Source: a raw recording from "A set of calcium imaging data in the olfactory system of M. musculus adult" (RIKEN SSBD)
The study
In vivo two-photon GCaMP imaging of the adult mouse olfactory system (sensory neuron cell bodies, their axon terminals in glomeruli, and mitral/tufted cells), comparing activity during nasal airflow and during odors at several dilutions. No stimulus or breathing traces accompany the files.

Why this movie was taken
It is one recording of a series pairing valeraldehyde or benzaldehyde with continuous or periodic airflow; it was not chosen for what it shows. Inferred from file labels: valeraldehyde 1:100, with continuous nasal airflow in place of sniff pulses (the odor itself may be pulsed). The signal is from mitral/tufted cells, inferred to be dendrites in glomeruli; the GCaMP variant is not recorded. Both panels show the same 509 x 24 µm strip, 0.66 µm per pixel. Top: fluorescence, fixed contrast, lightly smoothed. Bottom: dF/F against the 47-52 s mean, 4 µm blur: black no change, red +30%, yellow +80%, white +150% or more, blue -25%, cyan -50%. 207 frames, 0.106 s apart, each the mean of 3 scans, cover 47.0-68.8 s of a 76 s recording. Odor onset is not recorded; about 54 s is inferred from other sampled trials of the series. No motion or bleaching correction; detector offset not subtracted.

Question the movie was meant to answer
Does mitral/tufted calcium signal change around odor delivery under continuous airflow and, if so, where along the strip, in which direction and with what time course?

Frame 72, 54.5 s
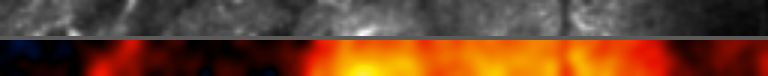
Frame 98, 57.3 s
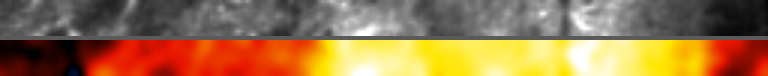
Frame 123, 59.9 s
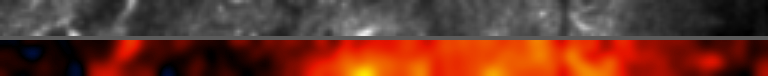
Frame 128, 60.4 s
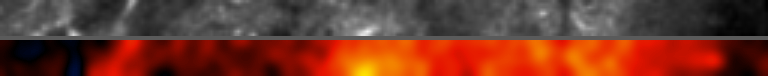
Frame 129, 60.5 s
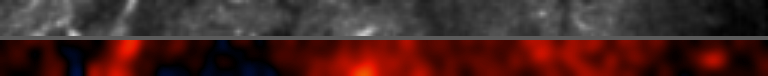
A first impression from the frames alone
One glomerulus-sized stretch responds about 0.1 s late and loses most of its response after the first wave. Seen: this stretch changed little at 54.5 s while the core was already up 45-65%. It then passed 100%, fell to about 50% on the second wave and to about 25% by the last. The mid-strip core kept most of its peak, and the late stretch still lagged by about one frame. Inference: less sensitive receptors could explain the lag, and receptor adaptation or presynaptic GABA-B inhibition the decline. Lateral inhibition recruited by the stronger core in the first wave is another option. The result is that valeraldehyde identity is carried by a different set of active glomeruli in the first pulse than in later ones.

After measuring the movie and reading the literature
One glomerulus answers late, then fades fast
In a mouse smelling rhythmic waves of valeraldehyde, one glomerulus-sized patch of the olfactory bulb lit up about a tenth of a second after its neighbours and answered the first wave strongly but later waves only weakly, while its brightest neighbours kept most of their peak.

What cannot be tested comes first: no axon imaging, pharmacology, dilution series or stimulus trace accompanies these movies, so cause is inference. All six movies show one strip.

Each glomerulus collects axons carrying one receptor, so neighbours can answer an odor at different times and with different staying power. The first reader saw one stretch do both, and the pixels agree. Ten waves, 0.604 s apart, begin at 54.5 s. The core was already up 49-62% when this 90 um stretch was at +3%. It rose 111-131 ms later, reached +125%, then gave 51, 44, 33 and finally about 25%. Last peaks were 0.21 of the first, against 0.77-0.87 in the core. All 13 bins inside it behave alike. Three-scan averaging cannot create such a lag, clipping does not create the contrast, and motion was at most 0.35 px.

Some measurements narrow the claim. Most of the loss occurs between the first and second wave; after that the swing is steady. By swing, the core also falls, to 0.44-0.59, so part of its apparent persistence is a raised floor. The slanting process fades too (0.43-0.46).

The decline repeats in 5 of 5 other movies; the lag behind core3 in 3 of 5, being nearly absent for benzaldehyde (7 and 30 ms), where decline is deepest (0.12-0.14). A right-hand stretch lags 66-67 ms with valeraldehyde but keeps 0.70-0.73, and drops to 0.26-0.27 with benzaldehyde. Lateness and fading are therefore separable, and fading follows the glomerulus-odor pair. That favours specific adaptation, peripheral or presynaptic, over a rule that late glomeruli are silenced by early ones, without excluding inhibition.

'The core keeps its peak' holds fully in 2 of 6 movies. With periodic airflow core2 fell to 0.32-0.45 while the late stretch kept 0.38-0.42. The late stretch thus adapts less with periodic than continuous air (2 trials each), but its first response also differs and delivery is unknown; this is only a lead.

The reader's conclusion that identity is carried by a different set of glomeruli in the first pulse is not shown: one stretch loses weight but remains active at about +25%, and no decoding was tested.

Nearest known is Moran and colleagues (PMC8059884): odor- and glomerulus-specific latency and adapting or sustained responses over inhalations. Glutamate-receptor block reduces such adaptation, and airflow rate reshapes bulb responses. The likely source, Iwata et al. 2017, could not be read and may plot these traces.

Verdict: robust in this strip, a new case of a known kind, mechanism untested.

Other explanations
1. Feedback presynaptic (GABA-B) or other bulb circuitry as main cause (about 20%). For: ionotropic glutamate block reduced adaptation after the first inhalation; the drop here is complete within 1-3 waves. Against: in a check GABA-B block changed gain, not inhalation-linked dynamics. Untested here.
2. Lateral inhibition from the stronger core (about 10%). For: the core leads, and in periodic movies later core2 peaks are lower and the late stretch declines less. Against: wave 1 reached near-core amplitude; with benzaldehyde core3 is weaker yet decline is deeper (core1 and core2 stay strong, so not excluded); no widespread surround inhibition in a check. Untested.
3. Odor delivery or clearance differing by airflow mode, for the airflow difference only. Core3 peaks and swings are alike (0.59-0.60 against 0.69-0.70 of first rise), but the late stretch's first response is itself larger in periodic trials (0.51-0.52 against 0.39 grey units), so the stimulus may differ. No flow or odor trace.
4. Scattered core light in the small late waves: one-frame lag argues against it as sole source; a fraction is possible.
5. Drift, bleaching, clipping: not the cause.

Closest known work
Nearest, PMC8059884 (passages read): mouse glomeruli show odor- and glomerulus-specific onset latency and adapting, facilitating or suppressive changes over successive inhalations, in glutamate input and mitral/tufted calcium. Same: late glomeruli, and adapting next to sustained ones. Left as new: only a hint that adaptation of one glomerulus differs between continuous and periodic airflow.
PMC8578712 (passages read): ionotropic glutamate block reduces adaptation.
PMC8474650 (passages read): output adapts more than input over repeated presentations; slower time scale.
PMC3027679 (passages read): nasal flow rate reshapes mitral/tufted odor responses in rat; cites sniff-frequency-dependent attenuation of glomerular input (Verhagen 2007, not read). Differs: units and field potentials.
PMC11908152 (passages read): heterogeneous mitral/tufted glomeruli across concentration; not wave-by-wave.
PMC3610170 (passages read): sniff-triggered amplitude by sniff number.
PMC6397951 and PMC4585128 (openings only): glomerulus-specific latencies; habituation from reduced peripheral input.

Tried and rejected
Clipping as source of the contrast: rejected, grey agrees. Motion: rejected here; left-end shifts at most 0.55 px in four movies, 1.55 and 1.65 px in movies 53 and 48, small beside a 130 px stretch. Earlier 106 px shifts were registration failures over a responding region; they vanish at the quiet left end. Three-scan averaging: simulated lags of 100-120 ms are recovered within 5 ms, and zero lag gives zero; 30-60 ms lags carry 10-16 ms error. Travelling wave: rejected, lag flat inside the stretch. A progressive six-second fade: narrowed to a drop by waves 2-3. Only 47-68.8 s is available; the excerpt contains baseline and all ten waves. Fixed +15% latencies in periodic trials discarded (baseline waves cross it).

